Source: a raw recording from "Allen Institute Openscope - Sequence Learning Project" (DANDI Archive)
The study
Head-fixed mice on a running wheel passively watch three 2 s greyscale natural movie clips (A, B, C) while several visual cortical areas are imaged. Random-order sessions come before and after training on the fixed order A-B-C. The study asks whether cortical neurons come to predict a learned sequence, and whether this is common to several areas.

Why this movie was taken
It is one of many recordings in the collection, not chosen for its content, and may be uneventful. It is a training session (repeats 404-414 of 500; 2 earlier training sessions on record), 40 min in. Awake female mouse 686385, 164 days old, Cux2-CreERT2;Camk2a-tTA;Ai93; GCaMP6f in upper-layer excitatory neurons brightens when a cell fires. Two-photon imaging of anteromedial visual cortex (AM), 175 µm deep. Left: fluorescence, fixed contrast. Right: dF/F against each pixel's median in this clip, 0% black to +38% white, extra smoothing; flickering speckle is noise. 142 frames over 59.26 s (about 0.42 s apart), each averaging 4 raw frames; 1.21 µm pixels. Clips run back to back: A starts at -1.3 s, B 0.7, C 2.7, A 4.7, and so on about every 2 s. Recorded running speed is 0 throughout. Motion-corrected by the authors; no bleaching correction; orientation may be rotated or mirrored.

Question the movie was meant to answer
Does fluorescence in this AM field change during the repeated A-B-C sequence, and if so where, when, and with any relation to the clips?

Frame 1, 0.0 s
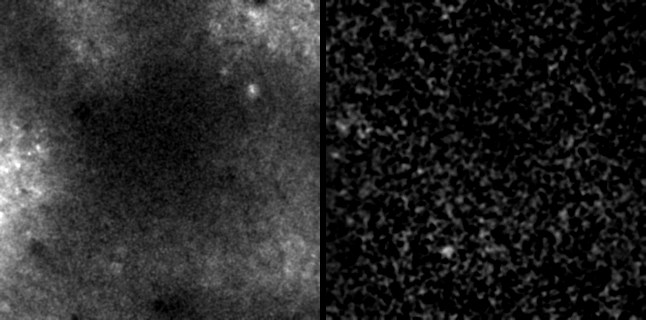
Upper-layer excitatory neurons in this patch of AM, a higher visual area, receive input from primary visual cortex, thalamus and other cortical areas, and excite one another under the control of unlabelled inhibitory cells. When one fires, calcium enters through voltage-gated channels, binds GCaMP6f and raises its fluorescence within tens to hundreds of milliseconds; the signal then decays over several hundred milliseconds, so at this sampling a burst should span a frame or a few. Training on a fixed A-B-C order tests whether recurrent and feedback circuits come to anticipate the next clip, beyond responding to its content.

Clip A has been playing for 1.3 s and the mouse is stationary. Most of the tissue shows no activity above noise. One compact site is raised above its own median, about the size of a small soma or a piece of one, and probably marks a firing cell; a weaker, patchy rise borders the brightest neuropil. Resting fluorescence is very uneven: granular neuropil is bright in two regions, but a broad dim zone lies between them, probably shadowed by a blood vessel above, and few somata are distinct. The one conspicuous bright spot shows no matching rise, so it reflects high resting signal, perhaps indicator-rich or autofluorescent material. One frame cannot link any activity to clip A.

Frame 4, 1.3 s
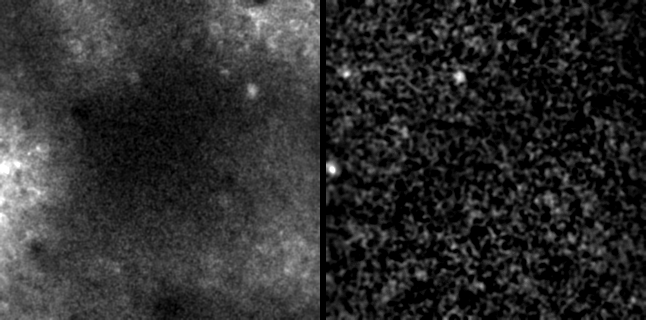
A few upper-layer neurons probably fired together about half a second after clip B replaced clip A. Three separate compact sites, absent just after the switch at 0.8 s, are raised by 1.3 s. The strongest lies in the bright neuropil at the field margin, and another at the edge of the dim zone now stands out in raw fluorescence too, which argues against noise. Their small size and wide spacing suggest sparse recruitment of individual cells or thick dendrites rather than one spreading wave.

The background is also slightly higher across much of the field. This could be summed calcium in many axons and dendrites responding to shared input, though a small focal shift could add to it.

The site active at 0.0 s had faded by 0.4 s, consistent with the end of a brief transient. Visual delay plus GCaMP6f rise could fit a response to clip B, but spontaneous firing fits equally; one B presentation cannot separate response, prediction and coincidence.

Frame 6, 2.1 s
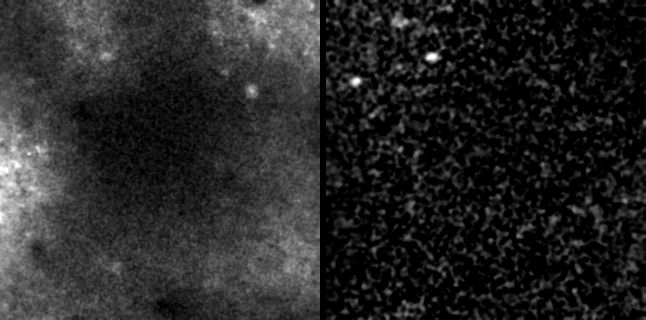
Firing appears to pass between different sparse neurons as clip B plays, rather than one group staying active. The three sites raised at 1.3 s are gone by 2.1 s. The one at the bright margin is still weakly raised at 1.7 s, so its calcium fades over about two frames, while the other two drop within one. Two other sites rise at 1.7 s and have almost vanished a frame later. By 2.1 s two new sites are strong, and one also brightens in raw fluorescence within the granular neuropil, which supports a real transient. The other lies close to an earlier site but is displaced while the constant bright spot stays put, so it is probably a neighbouring cell or process.

The diffuse background has also fallen, consistent with neuropil activity subsiding or a small focal shift reversing. Different cells could be preferring different moments of the clip, but unrelated spontaneous bursts would look the same. Clip C has not begun, so these late transients cannot be responses to it; anticipation remains untested.

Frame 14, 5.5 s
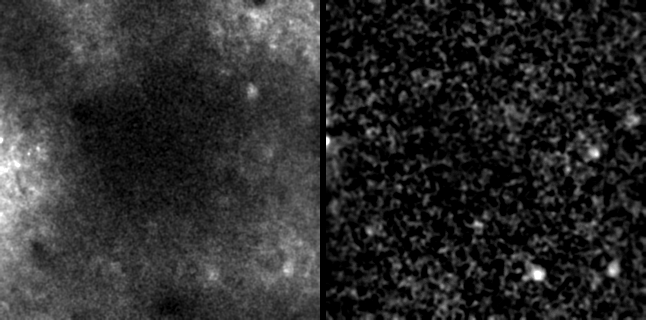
Activity in this patch of AM stays sparse and brief, then several neurons probably fire together during clip A. Late in clip B, the cell in the granular neuropil, at the edge of the dim zone, stays bright at 2.5 s, so its transient spans at least two frames. It is nearly gone at 2.9 s, 0.2 s into C, when a site on the opposite border of the dim zone is briefly raised. By 3.4 s both are quiet and two other sites are strong, one with short extensions in raw fluorescence suggesting a soma with proximal dendrites. These have vanished by 3.8 s, and the field is nearly silent at 4.2 s, still within clip C.

One cell fires at 5.0 s, beside a site active at 2.5 s but displaced from it, so it is probably a neighbour. By 5.5 s, 0.8 s into A, several new, widely spaced sites are raised, two clearly bright in raw fluorescence too, and the background rises again, as it did after B began. The shared rise could be visually driven neuropil input or a small focal shift. It is absent at the comparable time after C began, so it does not follow every clip change.

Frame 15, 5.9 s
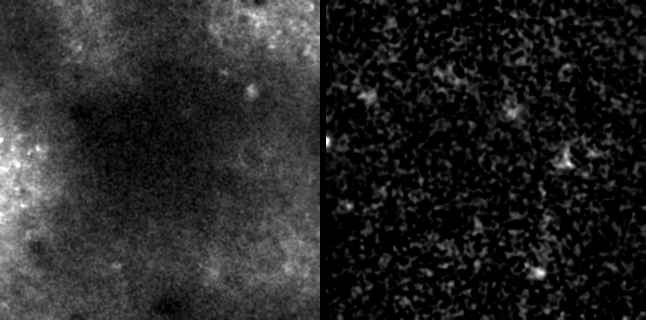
The active set of neurons turns over again as clip A continues, with some cells' calcium falling while others start to fire. One of the strongest sites at 5.5 s is still raised but weaker, as expected if GCaMP6f is unbinding calcium after a burst, perhaps with a few further spikes. A neighbour that was also bright has dropped to background within one frame, and a third is nearly gone.

Meanwhile a site between these cells and the dim zone switches on with a three-pointed outline, possibly a soma with proximal dendrites or a branching dendrite. Weaker, patchier rises appear or strengthen at a few other sites. The site at the extreme field margin stays bright, though edge motion could contribute there.

The diffuse background has subsided, so the shared rise was brief, through neuropil decay or a reversed focal shift. At nearly the same point in the previous A, at 0.0 s, only one compact site was clear, so the number of active sites is not reproduced across these two repeats.

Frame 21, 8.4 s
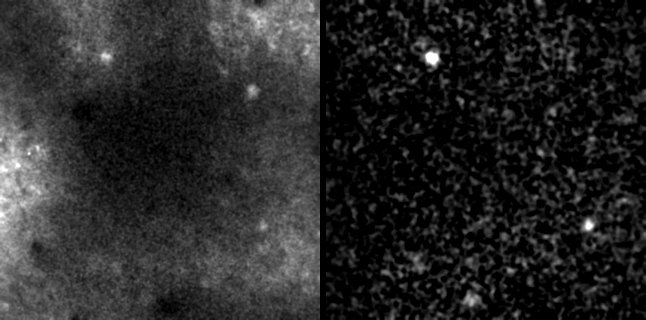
One neuron now fires at the same point of clip B in two consecutive sequences. At 8.4 s, 1.7 s into B, the cell at the edge of the dim zone that fired late in the previous B (2.1 and 2.5 s) switches on again in the same place, visible in raw fluorescence too. A second compact site appears with it, and a weaker one persists from 8.0 s. C starts 0.3 s later, so it drove none of them; late-B content, anticipation or coincidence remain possible.

The calcium left from clip A clears unevenly: the three-pointed site is dark by 6.3 s, when the most persistent cell is still raised. Around the switch to B at 6.7 s, three sites light up. The strongest, in the bright neuropil, lies where a cell fired at 5.0 s, so that cell has probably fired again. Another, with a ragged, radiating outline, perhaps a soma with proximal dendrites, lies where a weak patch rose just after the previous switch to B, at 0.8 s. These rise too close to the switch to be assigned to late A or early B.

By 7.6 s the field is nearly silent, and the background rise that followed the previous B does not clearly recur.

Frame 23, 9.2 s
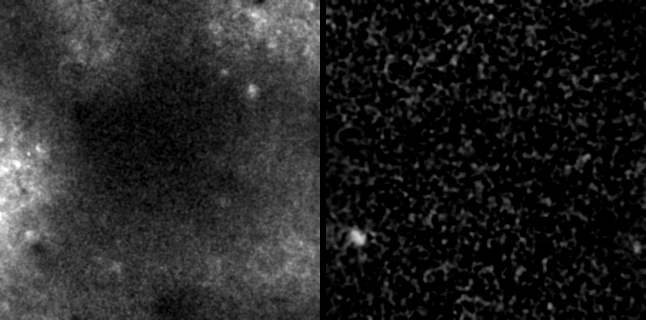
The neuron that has now fired late in two consecutive B clips stays loaded with calcium across the switch to C, then falls silent as a different cell becomes the strongest source. Its partner drops to background by 8.8 s. The repeating cell, at the border of the dim zone, stays strong then, probably from further spikes because decay alone should have dimmed it, and is gone by 9.2 s. Its firing began before C, so C did not start it. At 8.8 s, 0.1 s into C, the site on the opposite border of the dim zone is weakly raised, as it was just after the previous switch to C at 2.9 s.

By 9.2 s, 0.5 s into C, a compact site glows beside a small dark profile, probably a vessel, and brightens in raw fluorescence too. It lies where a site was active at 2.5 s, late in B, so this cell is not tied to one clip moment. A weaker site at the field margin, up at 8.8 s, is fading, and edge motion could contribute there.

The diffuse background is lower than at 8.4 s, so C again brings no shared rise.

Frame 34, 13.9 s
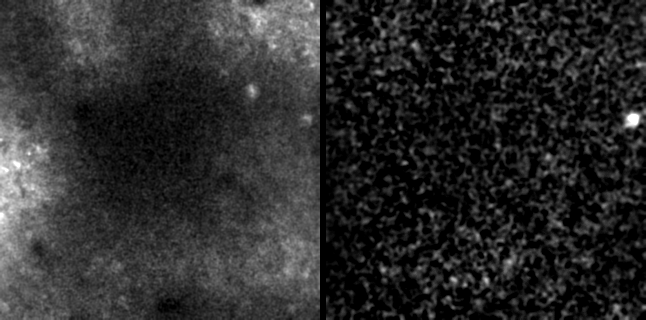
One neuron returns at nearly the same point of clip A, while others keep turning over. A cell that was raised 1.3 s into A at 0.0 s bursts in the same place at 11.8 s, 1.0 s into A, and is almost dark at 12.2 s, which fits rapid decay after a brief burst. It was not clearly active in the A between, so the match could still be chance. At 12.6 s, as A ends, the site that lit up at the previous switch to B is weakly raised again.

The cell beside the dark profile is brighter at 10.1 s than at 9.2 s, so it probably fired further spikes during C. A close neighbour and a distant cell are also active by then. All three are silent at 10.9 s, when an intense site appears at the field margin; A is only 0.2 s old, so a response to it is unlikely, and edge motion could add.

By 13.9 s, 1.2 s into B, one cell is strong and visible in raw fluorescence. The diffuse background is up again, later after the switch than in the first B; in the second B it rose only weakly, near the end. That irregularity leaves internal-state changes or focal shift possible.

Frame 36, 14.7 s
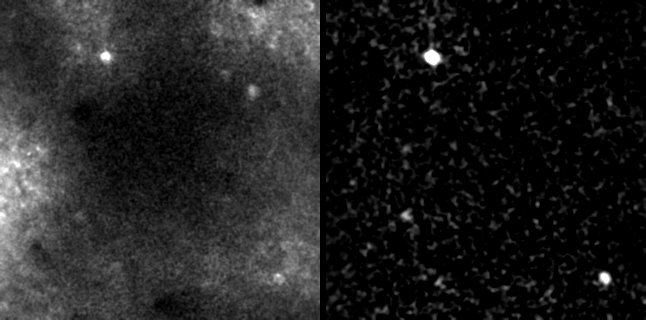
The same neuron fires for the third time as a clip B ends, while the cell that was strong at 13.9 s has gone quiet. The repeating cell, at the edge of the dim zone, builds in two steps, from a modest rise at 14.3 s to one of the strongest signals so far at 14.7 s, standing out clearly in raw fluorescence. This suggests spikes adding calcium faster than GCaMP6f releases it. It was also active at 2.1-2.5 and 8.4-8.8 s, so it has fired near the end of all three B presentations and not in between.

A second, distant cell appears within one frame. A third site, weakly raised on the opposite border of the dim zone, is the one raised just after the two earlier switches to C.

The diffuse signal falls meanwhile, most clearly by 14.7 s, so these bursts are not part of a field-wide brightening. The fall could be neuropil activity subsiding or a small focal shift.

C is only just starting, too soon to have driven the repeating cell. Three matches out of three make coincidence less likely and leave a response to late-B content, or anticipation of C, as the main readings.

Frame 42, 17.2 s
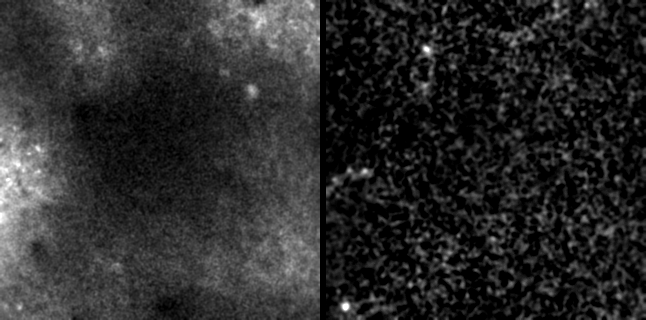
The firing seen late in clip B dies away as C begins, the patch goes nearly silent, and then diffuse activity returns around the switch to A. By 15.1 s one of the two bright cells is at background and the other leaves only a weak remnant, as expected when spiking stops and GCaMP6f releases calcium. A site at the field margin, visible in raw fluorescence, switches on 0.4 s into C and stays strong at 15.6 s, then is gone a frame later. That timing suits a response to C, but a different cell led at this point in the previous C, and edge motion could contribute.

Late C is almost silent at 16.0 and 16.4 s, as at 4.2 s but unlike 10.1 s. By 17.2 s, 0.5 s into A, the background is up across much of the field and two compact sites are active. A row of puncta in the bright neuropil, faint at 16.8 s, is clearer, probably a dendrite or axon. The background rise may have begun by 16.8 s, too soon for A to drive it, so spontaneous activity or focal shift remains possible.

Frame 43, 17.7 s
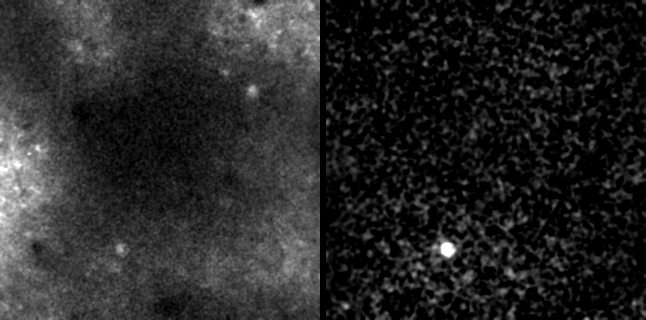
One neuron fires a strong burst about 1 s into clip A, its third appearance near this point of the clip, while the activity seen half a second earlier dies away. Its compact signal, within noise at 17.2 s, reaches the top of the dF/F range within one frame. A discrete round spot also appears in raw fluorescence, so this is a real transient and probably a soma in which several closely spaced spikes loaded GCaMP6f with calcium. Its surroundings stay near noise, so the burst does not recruit neighbours detectably.

The same place was raised 1.3 s into A at 0.0 s and strongly 1.0 s into A at 11.8 s, and has been quiet outside A. It missed or barely joined only the A that began at 4.7 s. This pattern suits a response to a particular moment of A, delivered in some repeats and not others.

The two earlier compact sites have fallen to background or a faint remnant. The row of puncta has vanished as a unit, which fits one dendrite or axon clearing its calcium. The background rise has also subsided over much of the field, so a small focal shift reversing could have contributed to the puncta's loss.

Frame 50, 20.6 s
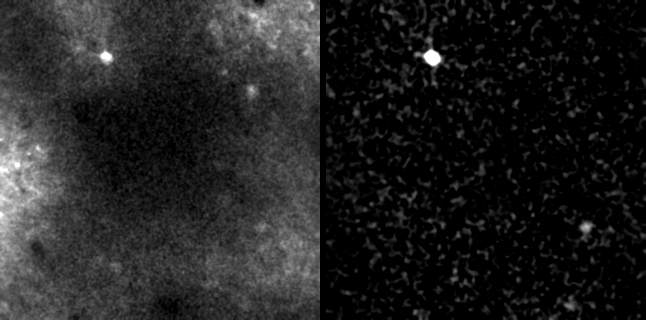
Firing falls nearly silent after the burst in clip A, then the late-B neuron returns for the fourth time in four sequences. By 20.6 s, 1.8 s into B, the cell at the edge of the dim zone goes from background to one of the brightest points in raw fluorescence, probably through a rapid train of spikes. It occupies the place active at 2.5, 8.4 and 14.7 s, each time near the end of B. C has not begun, so it drove none of these bursts, and a spontaneous origin now looks unlikely. Late-B content and anticipation of C still cannot be separated, because C always follows B here.

The neuron that burst at 17.7 s is much dimmer at 18.1 s and near background by 18.5 s, so its spiking probably stopped and GCaMP6f released the calcium within about two frames. Early B brings a moderate background rise at 19.3 s, smaller than at 17.2 s, from neuropil activity or a small focal shift.

At 20.2 s a cell near the field margin fires, visible in raw fluorescence too, and has nearly vanished a frame later. A weaker site at 20.6 s lies at the place that accompanied the late-B cell at 8.4 s, displaced from one faintly raised at 19.8 and 20.2 s.

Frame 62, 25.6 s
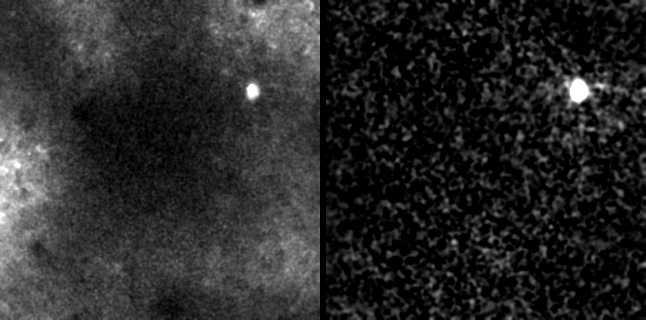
A single neuron probably fires a powerful burst 0.9 s into clip B, and it changes how the constant bright spot should be read. That spot, little changed at 24.8 s, brightens strongly by 25.6 s and saturates the dF/F range, far beyond the modest background rise. Inert autofluorescent material would not do this, so my first note's autofluorescence option is unlikely: this is probably a living cell or thick process with high resting GCaMP6f signal, though a focal shift could contribute. A weak rise in the same place at 21.4 s, 0.7 s into C, may be an earlier, smaller event.

Early in C, at 21.0 s, the late-B cell still holds calcium and the site on the opposite border of the dim zone is strong, its fourth rise around a switch to C. Both have cleared by 21.9 s. Firing through the rest of C and A is faint and scattered; the neuron that burst in A at 17.7 s barely rises this time.

At 24.8 s, as B starts, two sites are modestly raised. One is the ragged site seen at earlier A-to-B switches (6.7 s). The other matches the weaker site seen late in the previous B, so this probable cell reactivates at a different clip phase.

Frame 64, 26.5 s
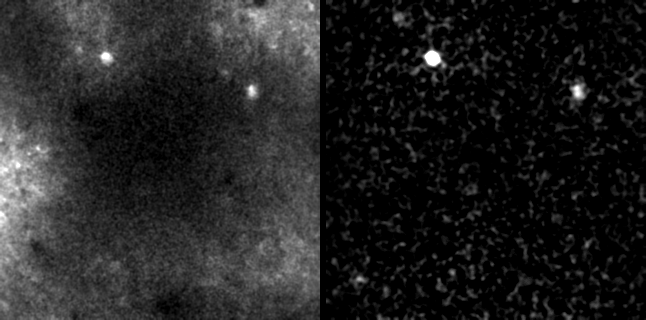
The late-B neuron starts a strong burst for the fifth time in five sequences, while the constant bright spot partly clears its calcium. The cell at the edge of the dim zone is silent at 25.6 s, clearly raised at 26.1 s and at the top of the dF/F range by 26.5 s, with a compact spot in raw fluorescence. This two-step build suggests continued spiking that loads GCaMP6f faster than calcium unbinds. It occupies the same place as at 2.5, 8.4, 14.7 and 20.6 s, at 1.7-1.9 s into B each time.

The bright spot falls toward its resting brightness over the same two frames, keeping its position but still well raised, as expected of indicator decay after a large burst. The opposite courses of the two cells make a shared focal shift an unlikely cause, which strengthens the reading of the constant spot as a living cell. The diffuse signal has fallen, and two other sites are only weakly raised.

C is still about 0.3 s away, so it drove neither burst. Five returns of one cell at one phase tie it to the stimulus sequence; whether late-B content or expectation of C drives it cannot be told from a fixed order.

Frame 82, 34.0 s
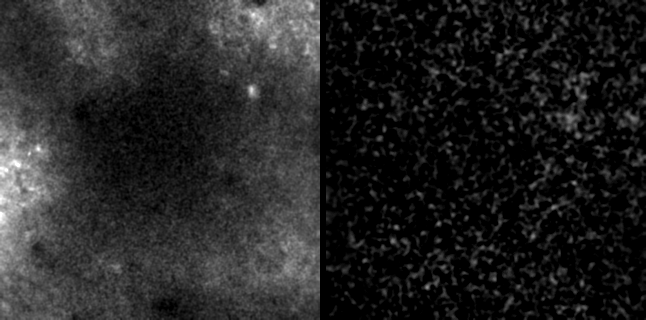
The late-B neuron fires for a sixth consecutive sequence, and other sites keep time with the clips too. The cell at the edge of the dim zone, nearly clear by 27.3 s, begins to rise at 32.4 s and is plainly active at 32.8 s as B gives way to C, at less than half its previous peak. It starts before C, so C did not start it. The site on the opposite border of the dim zone is strong at 26.9 s and weaker at 32.8 s, again around the switch to C. The mid-A neuron bursts at 29.8 s, 1.0 s into A, and the ragged site returns as A ends, at 30.7 s.

The constant bright spot behaves differently. It is still strongly raised at 27.7 s, so it probably fired further spikes; it is weak by 29.0 s and at rest by 30.3 s. It stays quiet at 31.5 s, 0.8 s into B, near the phase of its 25.6 s burst, which weakens locking to B.

A cell with a thin process, probably a dendrite, fires late in A and is gone by 31.5 s. At 32.8 s a broad, irregular patch also rises near the constant spot, probably local neuropil or an out-of-focus cell; only a faint remnant persists at 34.0 s.

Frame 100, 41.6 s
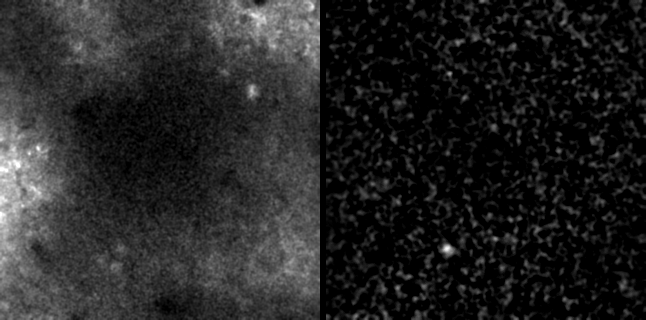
Clip-timed firing continues: the mid-A neuron and the late-B neuron both return on schedule. The mid-A cell bursts at 35.7 s, 0.9 s into A, is still raised at 36.1 s, and is active again at 41.6 s, 0.8 s into the next A, less strongly but visible in raw fluorescence. Its timing after A begins is steady while its size varies, as expected of a response whose spike count changes between repeats.

The late-B cell, silent at 37.8 s, begins to rise at 38.2 s, peaks at 38.7 s just before the switch, still saturates the dF/F range at 39.1 s and is at rest by 40.3 s. Its spiking therefore began about 1.5 s into B, and C could only have prolonged it. The surrounding signal is low, which argues against a shared brightening. This is its seventh burst in seven B presentations.

The ragged site is raised around the A-to-B switch, at 36.6 and 37.0 s. One modest compact site appears late in C, at 40.3 s, where a cell was active during A at 5.5 s, so that cell is not tied to A. The constant bright spot stays at rest, so its earlier bursts do not recur reliably.

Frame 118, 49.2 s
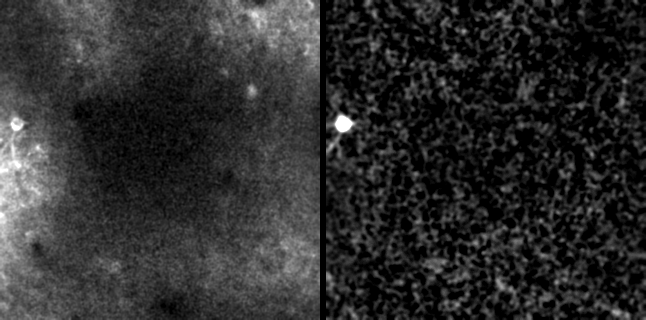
One neuron fires what is probably an intense burst about 0.5 s into clip B, the clearest soma so far. Silent at 47.9 s, it now saturates the dF/F range beside the bright neuropil. Its raw fluorescence forms a ring around a darker centre, as expected of a soma whose cytosolic GCaMP6f is largely excluded from the nucleus. A thin process, probably a dendrite, brightens with it, consistent with calcium entering soma and dendrite together. The timing allows a visual response to B, but this cell was at most weakly active in earlier B presentations.

The late-B neuron has meanwhile fired for the eighth time. It is modestly raised at 43.7 and 44.1 s, peaks at 44.6 s, 1.8 s into B, stays strong at 45.0 s and is almost clear at 45.4 s. The ragged site rose at the A-to-B switch (42.9 s), and the site on the opposite border of the dim zone rose just after C began (45.0 s). The mid-A neuron, dark by 42.9 s, does not clearly fire in the A that began at 46.8 s.

The diffuse signal also rises across the field at 49.2 s, as about 0.5 s into the first B. This could be shared neuropil input, but the rise was absent in other repeats, and a small focal shift may contribute.

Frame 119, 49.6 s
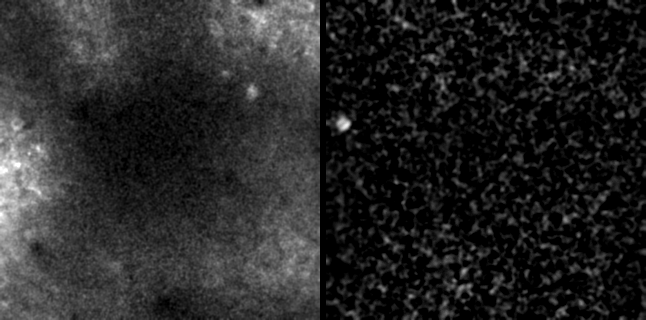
The neuron that burst early in clip B has probably stopped firing strongly, and its calcium is now clearing. Its soma stays raised in the same place, but it has dropped from saturation to a smaller, uneven signal, and the ring in raw fluorescence has faded almost into the neuropil. A fall this large within 0.4 s fits calcium being pumped out and released by GCaMP6f after a short burst, though a few further spikes could be slowing it. Because the previous peak was clipped, the true drop is unknown.

The thin process is already at noise level while the soma remains visible. Thin dendrites generally clear calcium faster because they have more membrane per volume, but this one also started dimmer and could simply have fallen below detection.

The diffuse signal has subsided too, so a small focal shift may exaggerate both losses. No other cell clearly takes over. B is 0.9 s old and still playing, so this neuron's firing, even if driven by B, does not last through the clip.

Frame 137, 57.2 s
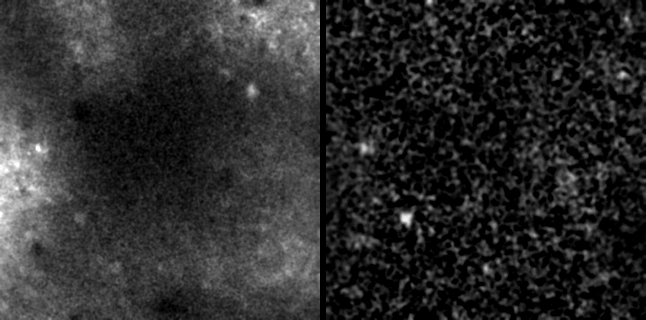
The late-B neuron and its early-C partner return together in two more sequences. At the edge of the dim zone the late-B cell is strong at 50.4 and 50.9 s, silent through C and A, and returns more weakly at 56.7 s, 1.9 s into B: ten bursts in ten B presentations. The site on the opposite border of the dim zone saturates at 50.9 s, as C starts, with a spot in raw fluorescence, is silent from 52.1 to 55.9 s, and returns at 56.7 and 57.2 s. It rises at or slightly after the late-B cell each time, so late-B content with a longer delay, or the B-to-C change, could drive it.

The mid-A neuron also fires, strongly, at 53.8 s, 1.0 s into A, after missing the previous A. The ragged site is weakly raised at 54.6 s, as A ends.

The early-B neuron has cleared its calcium by 50.9 s, so nothing of its burst persists. By 57.2 s the diffuse signal has risen too, from shared input or a small focal shift, but the compact early-C site exceeds it. Order stays fixed, so these cells could be reporting moments of the clips or expecting what follows.

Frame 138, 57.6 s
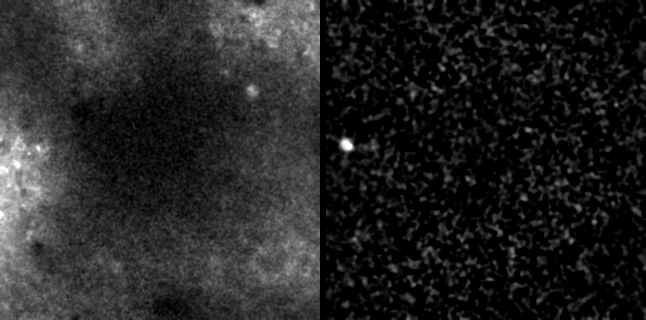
A different source probably fires briefly about 0.8 s into clip C, while the early-C site falls silent. The new source, in the bright neuropil near the field margin, goes from noise to the top of the dF/F range within one frame. It is compact and rounded, and its patch of neuropil brightens slightly in raw fluorescence, which fits a small soma or thick dendrite loaded with calcium by a brief burst. One frame cannot give a spike count. The weak site nearby at 57.2 s lies clearly to one side and has dimmed to a faint remnant, so the signal probably belongs to another cell.

The early-C site has cleared its calcium within 0.4 s, so its firing is confined to the switch and does not continue through C, as in earlier sequences. The diffuse signal falls as the new cell rises, which makes a field-wide brightening an unlikely cause. This source did not stand out at the same point of earlier C clips, so a spontaneous event is more likely than a reliable response to C.

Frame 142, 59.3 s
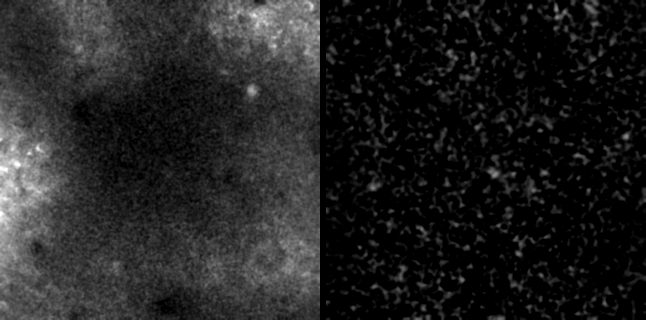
The source that peaked at 57.6 s goes from the top of the dF/F range to noise within one frame. GCaMP6f normally leaves a tail after a large burst, so a short event in a thin process or brief tissue movement in the bright neuropil is also possible. One weak site rises at 58.0 s, and late C is nearly silent by 58.4 s.

At 58.8 s two widely separated sites switch on, the stronger also bright in raw fluorescence, so probably a firing cell. A is only about 0.1 s old, too soon to have driven them; late-C content, anticipation of A or spontaneous firing remain possible. Both are gone at 59.3 s, leaving faint patches and no clear field-wide rise about half a second into A. The mid-A neuron is still silent, as it has been at this point before its bursts.

Over these sequences most events were brief and unrepeated, but four sites kept clip time. One fired at the end of all ten B presentations, one around nearly every switch to C, one weakly at every A-to-B switch, and one about 1 s into most A presentations. That is clip-locking; a fixed order alone cannot show whether it is content or prediction.

